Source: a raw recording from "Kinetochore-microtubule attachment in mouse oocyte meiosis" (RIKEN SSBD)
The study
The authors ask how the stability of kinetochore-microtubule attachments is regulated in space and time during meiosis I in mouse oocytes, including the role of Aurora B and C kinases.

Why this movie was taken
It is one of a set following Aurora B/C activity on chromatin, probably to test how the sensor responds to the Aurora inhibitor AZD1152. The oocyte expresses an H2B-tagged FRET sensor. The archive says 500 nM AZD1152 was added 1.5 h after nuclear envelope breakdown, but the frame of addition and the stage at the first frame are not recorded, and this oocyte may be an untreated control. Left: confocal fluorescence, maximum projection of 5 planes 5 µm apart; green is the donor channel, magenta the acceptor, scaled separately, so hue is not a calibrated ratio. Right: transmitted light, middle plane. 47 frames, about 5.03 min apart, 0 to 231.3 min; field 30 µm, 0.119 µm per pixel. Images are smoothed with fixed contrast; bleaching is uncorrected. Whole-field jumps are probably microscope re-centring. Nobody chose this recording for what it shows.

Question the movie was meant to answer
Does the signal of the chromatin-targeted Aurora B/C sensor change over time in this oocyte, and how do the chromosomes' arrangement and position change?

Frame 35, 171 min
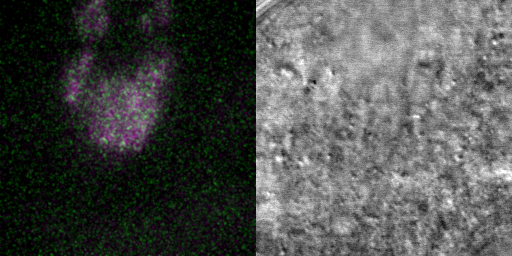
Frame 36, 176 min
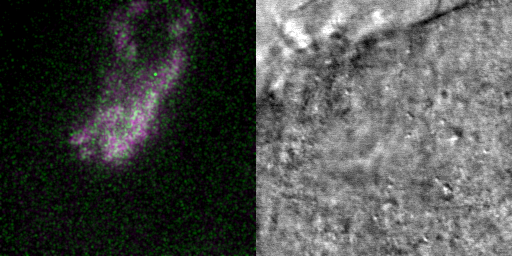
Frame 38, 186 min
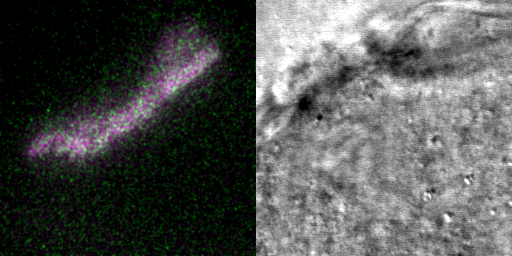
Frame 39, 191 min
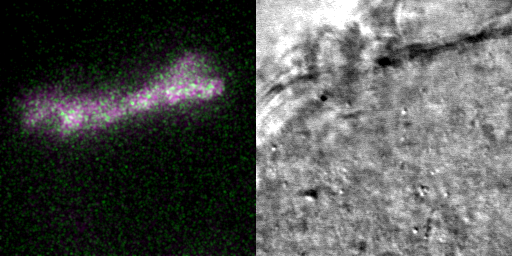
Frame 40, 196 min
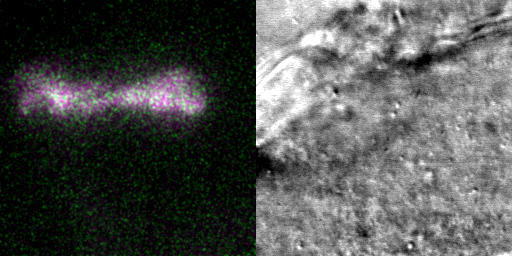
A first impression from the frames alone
Unaligned bivalents form one long linked band that thins in the middle, then falls back together without separating. Seen: the cup-shaped mass at 171 min becomes a band about 25 µm long at 186 min. The band is dumbbell-shaped with a thin bridge at 196 min. It then shortens steadily to 11-12 µm by 231 min, its dense ends closing from about 15 to 6 µm (191-211 min), and chromatin is never parted. Known: bivalents that keep arm cohesion or uncut chiasmata cannot part when pulled, and Aurora B/C loss weakens the checkpoint. Inference: a spindle in an anaphase-like state pulled on unaligned, still-linked homologues, then lost force and let them recoil. The reversal over about 35 min is the unusual part, because failed segregation is usually judged from end points. Main rival: a tilting curved sheet.

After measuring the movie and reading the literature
One egg's stretched chromosomes draw back together
In one of four filmed mouse egg cells, unaligned chromosomes formed a band about 25 micrometres long that then shortened, in the flattened image, into one clump, which looks like a division that started and failed, though the cause was not tested and tilting of the band could account for some of it.

What could not be tested comes first: there is no marker for microtubules, kinetochores or separase, no 3D length, and no record that this oocyte received the drug. The shape change is seen; its cause is inferred.

An oocyte finishing meiosis I should part paired homologues and push one set into a polar body. This one appears to have started and failed. Up to 166 min chromosomes lay scattered around a loose plate. By 186 min they formed one band 25.7 µm long, which thinned at 196 min to about half the density of its ends and shortened to 10.8 µm by 231 min. The shortening is robust to threshold and smoothing, and the signal total shows that chromatin did not leave the field. The waist never reached background in 10 of 10 frames, but the strictest threshold splits the mask at two times, so continuity is likely rather than proven. Part of the early lengthening is chromatin entering the field.

Stretching occurs in 3 of 4 movies; recoil into one mass in only 1 of the 3 that entered anaphase. In L10 single chromosomes are drawn into parallel threads, with no recoil by the last frame. L11 forms threads and a dumbbell on nearly the same clock as L12, then parts into two masses. Its sets approach but move apart again, so it does not repeat the recoil. All three share an early rise of acceptor over donor, while L8 stays flat and never enters anaphase. It is reasonable, though inferred, that L10-L12 received the inhibitor.

In L12 a lobed bulge lies over the band at 201-221 min, and the cortex is smooth at 231 min, judged in one re-centred plane. Extrusion followed by retraction is published for losing Aurora B and C together, in a paper that likens it to AZD1152 treatment. Abortive division is therefore the best reading, at about 65%.

The claim that homologues stayed linked by uncut cohesion is not supported. Lagging or entangled homologues would look the same, and L11 shows that parting is possible. Retained cohesion remains conceivable: juvenile oocytes with excess cohesion lag, and some retract the polar body.

The projection could have produced part or, less likely, most of the shortening. A simulated rigid rod tilted 65° shortens as much, with similar brightness. The threads in sister movies and the timing with the bulge argue against tilt alone.

The source's abstract does not mention this; its full text was unavailable. The failure is known (nearest opened paper PMC3937256). What is left is a time course in one oocyte. A dense z-stack with spindle, kinetochore and separase reporters would settle it.

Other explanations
(a) Tilt of a rigid band or curved sheet as the main cause of the shortening, about 20%; as a contributor, likely. FOR: the band turns in plane (133° to 180°, then to 80°) and planes are 5 µm apart. A simulated rigid rod tilted 65° shortens from 24 to about 12 µm, with summed signal 0.78-0.91 and brightness 1.55-2.16 times the start; observed brightness rises 1.8 times. AGAINST: observed sum is 1.03, slightly above the simulation; about 65° of tilt would be needed just as the bulge disappears; L10 and L11 show real stretched threads.
(b) Uncut bivalents (no separase activity or retained cohesion), pulled and recoiling. About 20%, a sub-case of the best explanation. FOR: waist without parting. AGAINST: L11 parts under what looks like the same treatment; no marker.
(c) Homologues cut but lagging, merotelic or entangled, re-merging after failed cytokinesis. About 45%, the other sub-case. FOR: L11 parting with a late thread; published retraction. AGAINST: L11's sets did not re-merge.
(d) Late tight metaphase plate seen edge-on, then rotated or compacted, about 10%. FOR: smooth curved band at 181 min. AGAINST: dumbbell, cortical bulging, timing shared with L11.
(e) Phototoxic collapse or chromatin compaction, about 5%. FOR: long imaging, compact end mass; L11's masses also brighten. AGAINST: does not explain the stretch.

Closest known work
Nearest opened: PMC3937256. Dominant-negative AURKC, which perturbs Aurora B and C: oocytes begin polar-body extrusion, fail cytokinesis, retract and end polyploid; the paper says this resembles ZM447439 and AZD1152. It includes a live H2B movie every 20 min (Movie S4, not viewable). Same: likely perturbation, start then failure of division. Differs: the passages read do not measure chromatin length or recoil. Left as new: a 5-min time course of projected chromatin shortening in one oocyte.
PMC4534787 (opened): review of Yang et al. 2010; Aurora B/C loss gives misalignment, premature segregation, cytokinesis failure and polyploid oocytes. No recoil kinetics in the passages read.
PMC2903667 (Yang 2010; tried, not in the open collection).
PMC4542505 (opened): review; AURKC-DN oocytes retract polar bodies; AURKB overexpression is said to leave unresolved chiasmata.
PMC13192740 (opened): juvenile mouse oocytes lag in anaphase I (92.2%) and 16.6% fail MI with polar-body retraction, attributed to excess cohesion. No Aurora inhibition.
PMC5430445 (opened): uncoupled chromatid separation and cytokinesis in meiosis II; more distant.
PMC2938479 (abstract only): yeast chromosomes stretch and recoil in early anaphase, towards separation.

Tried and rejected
- Constant total with rising brightness as a test against tilt: rejected, because a simulated tilted rod under five-plane maximum projection gives nearly the same result.
- Component counts and the L11 profile as proof of physical linkage in L12: not proof. The strictest threshold splits L12 at 181 and 201 min, and L11 reads 0.04 while a thread is still visible.
- L11's two sets closing in as a second case of recoil: rejected, because they move apart again at 226-231 min and are partly off the field. Retraction of L11's bulge was not measured and is not claimed, because the view is re-centred.
- Growth from 171 to 186 min as pure stretch: rejected, because chromatin was at or beyond the field edge and signal rose as it entered.
- L8 as an untreated control: not accepted. It starts at a different stage, its ratio is flat, and three late frames (41, 44, 45) lost signal.
- Absolute FRET ratios between movies: not compared, since each is scaled separately.

